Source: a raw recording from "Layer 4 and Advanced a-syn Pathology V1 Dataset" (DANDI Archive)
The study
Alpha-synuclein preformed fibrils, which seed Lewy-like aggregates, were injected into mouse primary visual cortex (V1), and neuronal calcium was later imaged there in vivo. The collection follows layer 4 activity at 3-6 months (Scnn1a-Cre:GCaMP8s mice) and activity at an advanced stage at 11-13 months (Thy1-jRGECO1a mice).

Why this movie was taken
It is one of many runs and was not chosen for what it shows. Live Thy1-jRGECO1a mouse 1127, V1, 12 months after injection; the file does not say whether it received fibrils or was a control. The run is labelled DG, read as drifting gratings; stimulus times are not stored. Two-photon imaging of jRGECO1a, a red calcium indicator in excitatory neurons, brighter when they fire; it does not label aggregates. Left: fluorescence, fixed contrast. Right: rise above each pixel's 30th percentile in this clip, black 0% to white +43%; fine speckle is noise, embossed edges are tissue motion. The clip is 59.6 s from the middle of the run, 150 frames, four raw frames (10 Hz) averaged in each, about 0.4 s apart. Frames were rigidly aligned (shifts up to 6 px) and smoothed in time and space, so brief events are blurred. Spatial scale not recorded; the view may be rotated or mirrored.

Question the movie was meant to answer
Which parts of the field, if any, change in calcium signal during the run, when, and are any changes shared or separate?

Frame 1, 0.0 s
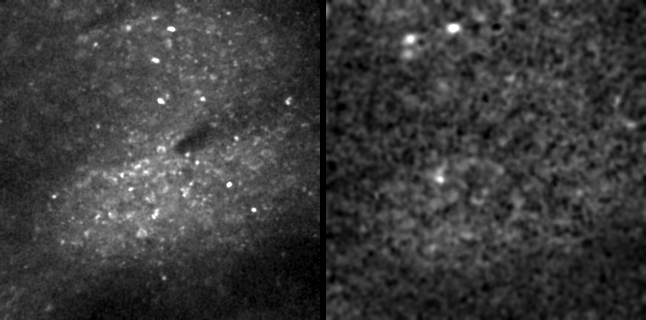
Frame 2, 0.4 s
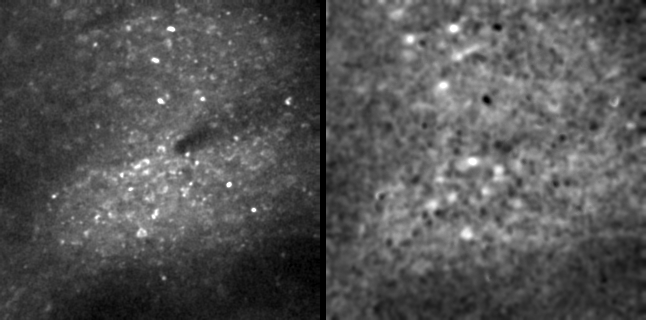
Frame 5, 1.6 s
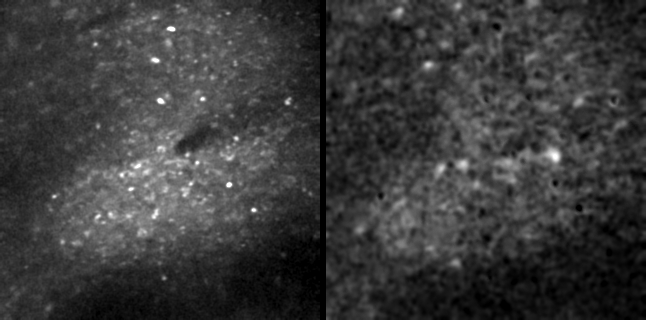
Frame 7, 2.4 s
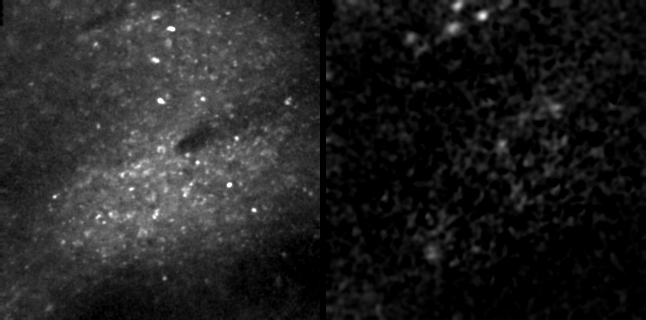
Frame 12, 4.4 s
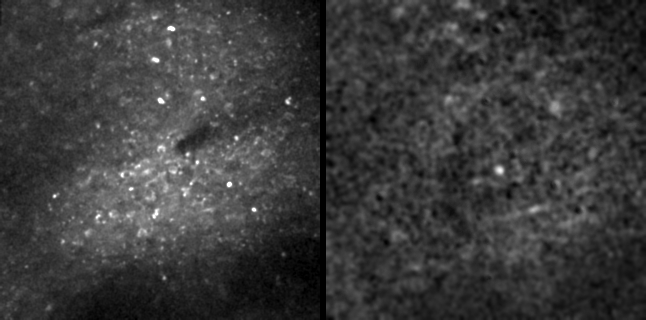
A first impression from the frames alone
One upper-edge group is active at the start and again near the end, largely off the shared peaks. Frames: two strong upper sites and a weaker neighbour at 0.0 s, plus one band site, all reappear in nearly the same places at 47.6 s. Most of the four upper sites standing out at 2.4 s are also lit at 57.6 s over an almost empty field. Two of the opening sites are bright at 44.0 s. They look much weaker in most middle frames. Inference: a stable local assembly entering an active state twice, perhaps tied to arousal. A focal plane at the start and end that differs from the middle would give the same result. The 0.0 to 47.6 s match is close to 12 cycles of 4 s, so a repeated stimulus is also possible.

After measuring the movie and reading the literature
Returning bright spots mostly follow a shifting view
The bright spots at the top that return near the end are two sets, not one: two spots brighten whenever the fine pattern of the whole field changes, as if another depth had come into view, while four others flash together briefly once, and probably also at the very start of the clip.

What cannot be tested comes first: there is no z-stack, stimulus timing, running or pupil record, so depth, stimulus and arousal are inferences. The same cells could not be found in the sister run.

The spots are real, but they are two sets. Four A sites, three upper and one about 120 pixels below, are bright at 0.0 s and again at 47.2-48.8 s. Two B sites at the edge rise at about 2-3.6 s, then from 49.6 s to the end. The split is not perfect: B1 lifts slightly with A, and A1 and A2 overlap B near 57.6 s.

B mostly follows what tissue is in view. Texture far from the group, with active sites masked, changes state at about 37 s and again with a jerk near 49.6 s. Both late states resemble brief moments in the opening four seconds. The strongest test used 254 spots chosen from mid-clip structure alone: 31 brighten and 22 dim at 49.6 s, against at most one at mid-clip pseudo-steps. The signed steps predict what the same spots do in the opening, rho 0.62, null maximum 0.27. Sideways motion, blur and gain do not explain it. A plane shift fits this well. It is not all: B1 also rises at 12.4 s, B fades after 56 s while the state barely changes, and a late template matches the opening only at 0.10-0.22.

A is different. It flashes 10 s into one texture state, and the states explain 11-17% of its variance, so brief co-activity is the better reading. The state score does dip during the flash, so depth is not closed. Two events, one cut by the clip start, do not make an assembly: correlation outside the events is about 0.3, which random site sets reach in 4-11% of draws, and 0 of 74 other sites repeat with A. A 4 s rhythm appears in both grating runs of this mouse and not in its spontaneous run, making a repeated stimulus plausible, but no unique 48 s repeat appeared.

Processing matters. Rigid alignment cannot correct depth; averaging four frames and 1-2-1 smoothing broaden flashes; excerpting truncates the first event and makes 'start and near the end' a property of the clip. The 30th-percentile baseline hides what is bright most of the time, but the effects are present in the left panel. Active sites track such states strongly in only 2 of 5 other movies.

The record reports none of this. Axial motion posing as activity in V1 is known (PMC7318612), and nothing here bears on synuclein.

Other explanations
Stable assembly re-entering an active state (A about 15%; A and B as one group about 5%). For: A1-A3 correlate outside both events, r 0.29, circular-shift p 0.002; middle 0.28, p 0.024. Against: random triples reach this in 7.5-11% of draws, random quadruples 3.7-5.6%; sites were chosen by the two events; A3 fires alone; the fourth member is about 120 px away. | Repeated stimulus driving A (about 45%; overlaps explanation 2). For: 4.0 s global rhythm here (32% of power) and in the same-mouse grating run (47%), absent from the spontaneous run; 47.6-48 s is about 12 cycles. Against: no unique 48 s lag peak; 0 of 74 other sites exceed z 2.5 at both events; lag-48 s similarity falls from 0.31-0.41 to -0.37 within 6.4 s. Stimulus times absent. | Arousal/running: fits the jerk; cannot be tested without pupil or running data. | Depth as whole cause of A (about 20%): see P dip above; cannot be closed without a z-stack. | Neural state alone producing P/Q: less likely, since 254 activity-unselected spots step both ways at once with a jerk; not excluded. | Lateral misalignment: unlikely, local epoch shifts <=0.36 px and regression.

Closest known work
Nearest: PMC7318612 (opened in passages): axial shifts of a few microns in mouse V1 two-photon imaging mimic or distort activity. Same: plane change posing as activity. Differs: synaptic boutons, vascular z reference, running measured. Left as new: nothing of principle, only this instance. PMC8376248 (opened in passages): V1 ensembles recur in spontaneous and evoked activity; differs in many cells and sessions spanning weeks. PMC8643497 (opened in passages): raised activity and whisking-related synchrony in S1 after striatal fibrils; this mouse's injection is unknown. PMC6181368 (not opened; abstract seen): the Thy1-jRGECO1a line.

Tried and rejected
One group: A1/A3 and B2 separate in time, though B1 joins A slightly. Depth as cause of everything: R2 11-17% for A. Lateral motion as cause of P/Q. Finding the cells in the sister run: registration failed, NCC 0.159, so not evidence of absence. Unique 48 s repeat: none. Wider recurrence of the opening pattern: 0 of 74 other sites; top-region map similarity of 0.0 s to the burst 0.43, not far above late frames at up to 0.38. Different positions of A1 at the two events (suggested by right-panel peaks): not borne out on the left panel.

